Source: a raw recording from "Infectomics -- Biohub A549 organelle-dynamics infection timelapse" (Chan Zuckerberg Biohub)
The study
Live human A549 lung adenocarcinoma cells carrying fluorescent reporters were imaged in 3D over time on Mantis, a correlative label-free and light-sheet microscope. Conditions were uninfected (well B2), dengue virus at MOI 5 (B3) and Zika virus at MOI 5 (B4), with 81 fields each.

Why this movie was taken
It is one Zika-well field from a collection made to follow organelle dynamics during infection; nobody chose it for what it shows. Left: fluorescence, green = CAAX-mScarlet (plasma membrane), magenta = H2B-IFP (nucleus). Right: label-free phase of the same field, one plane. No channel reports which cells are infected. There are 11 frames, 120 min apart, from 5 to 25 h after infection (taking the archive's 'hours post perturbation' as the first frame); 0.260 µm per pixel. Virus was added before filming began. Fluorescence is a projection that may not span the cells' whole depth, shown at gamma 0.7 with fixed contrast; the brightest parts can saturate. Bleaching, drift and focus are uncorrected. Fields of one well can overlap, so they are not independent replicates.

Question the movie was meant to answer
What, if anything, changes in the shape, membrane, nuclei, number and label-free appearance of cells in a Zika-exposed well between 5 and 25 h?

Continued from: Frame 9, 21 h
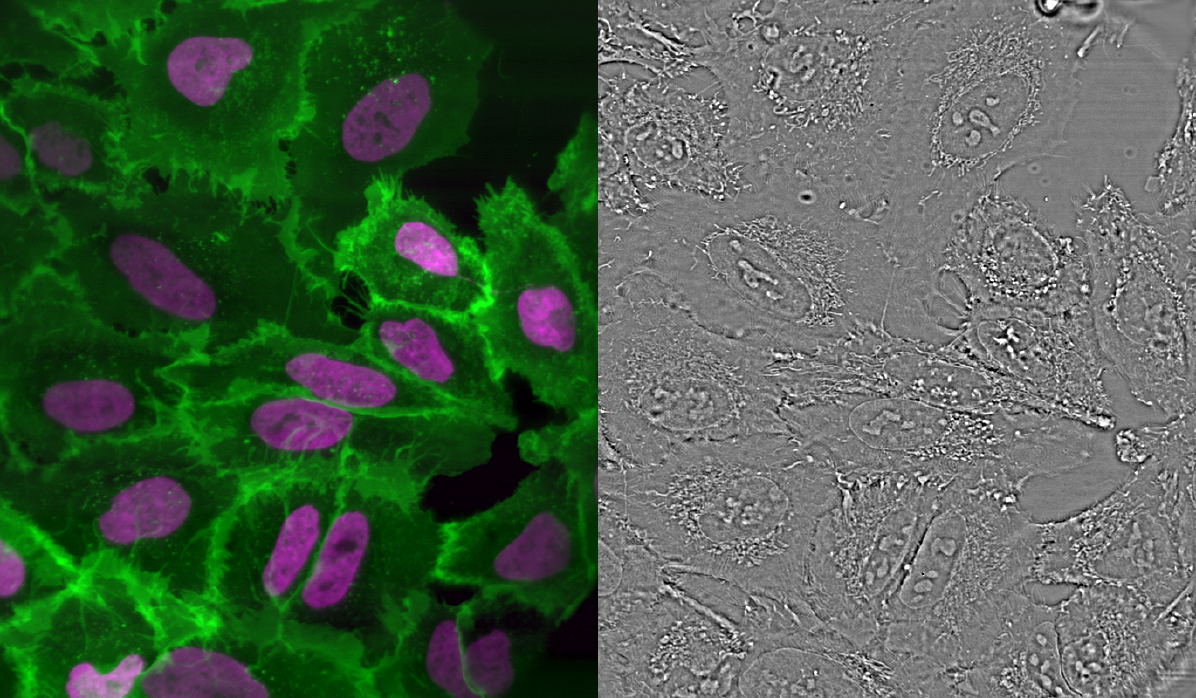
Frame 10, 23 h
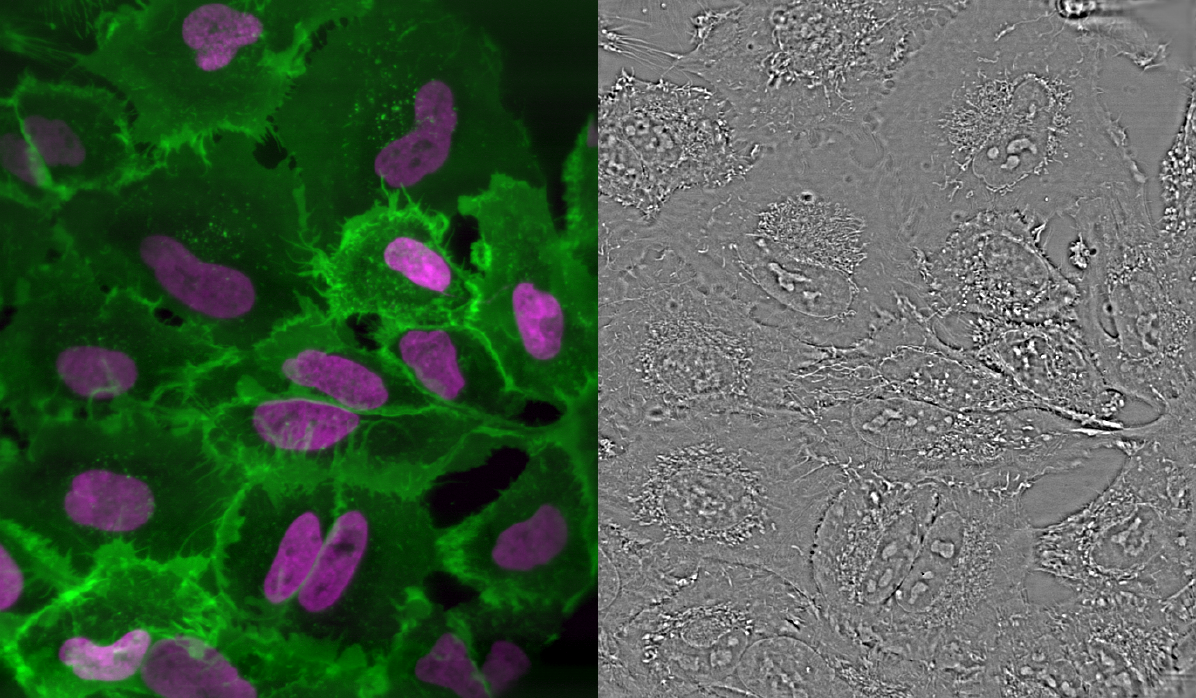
Two flat, weakly CAAX-labelled cells have bent their nuclei around perinuclear organelles. In the upper cell the smooth oval has become a kidney shape, and in the middle-left cell the elongated nucleus is now mildly bean-shaped; in both, CAAX-mScarlet dots and phase granules lie on the concave side. The organelles came first: both cells have held a granule cap beside the nucleus since 17 h, so the new event is the bending. The dots are probably endosomes or Golgi vesicles, and a centrosome-anchored cluster may be indenting the nucleus. In other work Zika replication vesicles cluster on one side of the nucleus in A549 cells (PMC13288479), so this is a suggestive change. But the upper nucleus also bent and recovered between 11 and 17 h, its notch at 19 h faced away from the granules, and crawling deforms nuclei. The upper cell is meanwhile spreading over open substrate.

The chromatin bridge persists between the two sisters, with parts of the H2B-IFP thread still visible as a sagging line. The triangular cell extends spiky protrusions over its neighbours as a gap opens beside its sister. Nucleoli persist, without widespread rounding or vacuolation.

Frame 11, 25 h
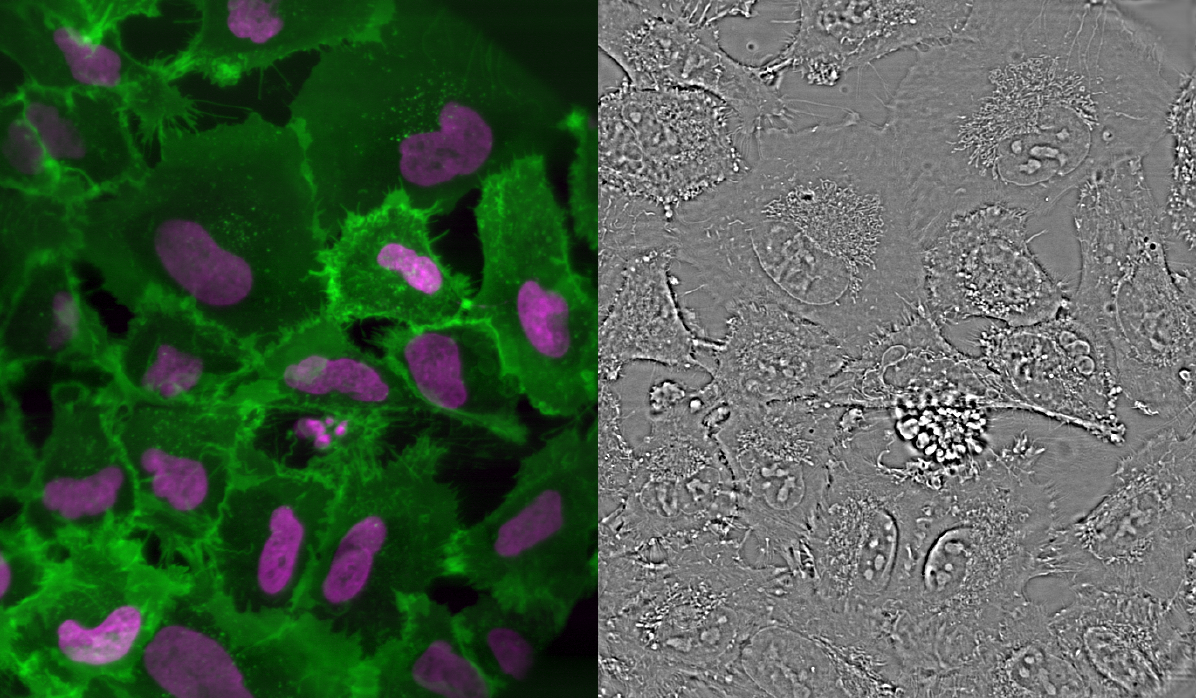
One mid-sheet cell has died, most likely by apoptosis: the nucleus crossed by membrane folds at 23 h is gone, and bright, compact H2B-IFP fragments lie there within a strongly refractive cluster of blebs. Its spread membrane has contracted, leaving a cleared patch that neighbouring protrusions border. Chromatin condensation, fragmentation and blebbing all fell within two hours. In other work Zika can trigger apoptosis, though wild-type A549 cells largely resisted it in one study using low virus doses (PMC7349056); spontaneous death or light stress could do the same.

Division continues beside this death. On the left, a nucleus of about 300 µm² has been replaced by two irregular ones of nearly 200 µm² each, with a CAAX boundary between them and similar brightness, so that cell has very probably divided. The nucleus above it has likewise given way to a smaller, irregular one with another, dimmer one nearby, a possible second division, though arrival from outside the field could contribute. The paired rod-shaped nuclei have moved apart as those daughters spread, and part of the chromatin bridge is still visible between the older sisters.

The upper nucleus remains notched around its granular organelles, now for two frames, while the middle-left one has relaxed slightly. Rounded phase bodies in a cell near the dead one may be vacuoles or engulfed fragments. By 25 h, the field shows one clear death amid movement and division, not widespread cytopathic change attributable to Zika.

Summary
A549 cells form a loose, crawling sheet. Protrusions pull cells into open substrate, contacts form and part, and division adds cells. At 5 h the cells were spread, with distinct nucleoli. By 7–9 h a broad isolated cell with extra chromatin bodies had given two daughters tied by a chromatin bridge. One reached the sheet by 11 h, both had settled by 15 h, and parts of the bridge were still visible at 25 h. The broad lower cell's nucleus, two-lobed at 5 h, was compact at 11 h, cleft at 13 h and prophase-like at 15 h; two paired nuclei replaced it by 17 h and had drawn apart by 25 h. Further divisions are probable below the hole and at the upper left edge by 19 h, each with a membrane boundary by 21 h, and on the left by 25 h. Several nuclei bent and recovered as cells moved. Two flat cells held granular organelles on one side of the nucleus from 17 h, and their nuclei bent around them at 23 h. At 25 h one mid-sheet cell had died, probably by apoptosis, with fragmented chromatin and blebs.

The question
The movie answers it partly. It shows clear changes, but cannot attribute them to Zika. Cell shape and membrane change through crawling and ruffling (5–15 h). Nuclei deform reversibly, and several cells probably divided (5–9, 15–19 and 23–25 h), so the field is not arrested. Intact nuclei in view rise from roughly 17 to 22, though movement across the field edges contributes. In phase, granule caps sit beside some nuclei from 17 h, and rounded bodies, possibly vacuoles, appear near the dead cell at 25 h. One death is clear; widespread cytopathic change is absent. At 21–25 h, about 25% of nuclear outlines here were clearly indented, against 14–16% in three uninfected fields and 52% in another Zika field; but this field already had about 21% at 5–9 h, overlapping nuclei count as indented, and each condition is one well. No infection marker is shown, and two-hour gaps hide mitosis and the course of death.

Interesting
Two flat, weakly CAAX-labelled cells keep granules and CAAX dots on one side of the nucleus for six to eight hours before and during its bending (17–25 h). A centrosome-anchored cluster, or Zika-remodelled ER, could indent it; in other work Zika replication vesicles cluster on one side of the nucleus in A549 cells (PMC13288479). I am confident of the association, but not of the cause, since the upper nucleus also bent and recovered earlier. Stain for ER, Golgi, centrosome and viral envelope or NS3, score more uninfected cells, and depolymerise microtubules.

The lower nucleus was two-lobed ten hours before its probable division and again at 13–15 h. This could be a long-standing nuclear shape persisting into prophase, deepened by early mitotic deformation and by part of the nucleus leaving the projected depth. Confidence is moderate. Image every few minutes through the full depth with lamin and tubulin markers, scoring pre-mitotic nuclei in infected and uninfected cells.

The isolated cell's extra chromatin bodies preceded a chromatin bridge between its daughters, first seen at 9 h and still partly visible at 25 h while both cells crawled. This probably reflects inherited chromosome instability; in other work actomyosin force is needed for such bridges to break (PMC7347108). Confidence in the bridge and the sisters' kinship is fairly high, but the mitosis was unseen and Zika need not be involved. Track lineages at shorter intervals, stain for bridge proteins such as BAF or PICH, and compare wells.

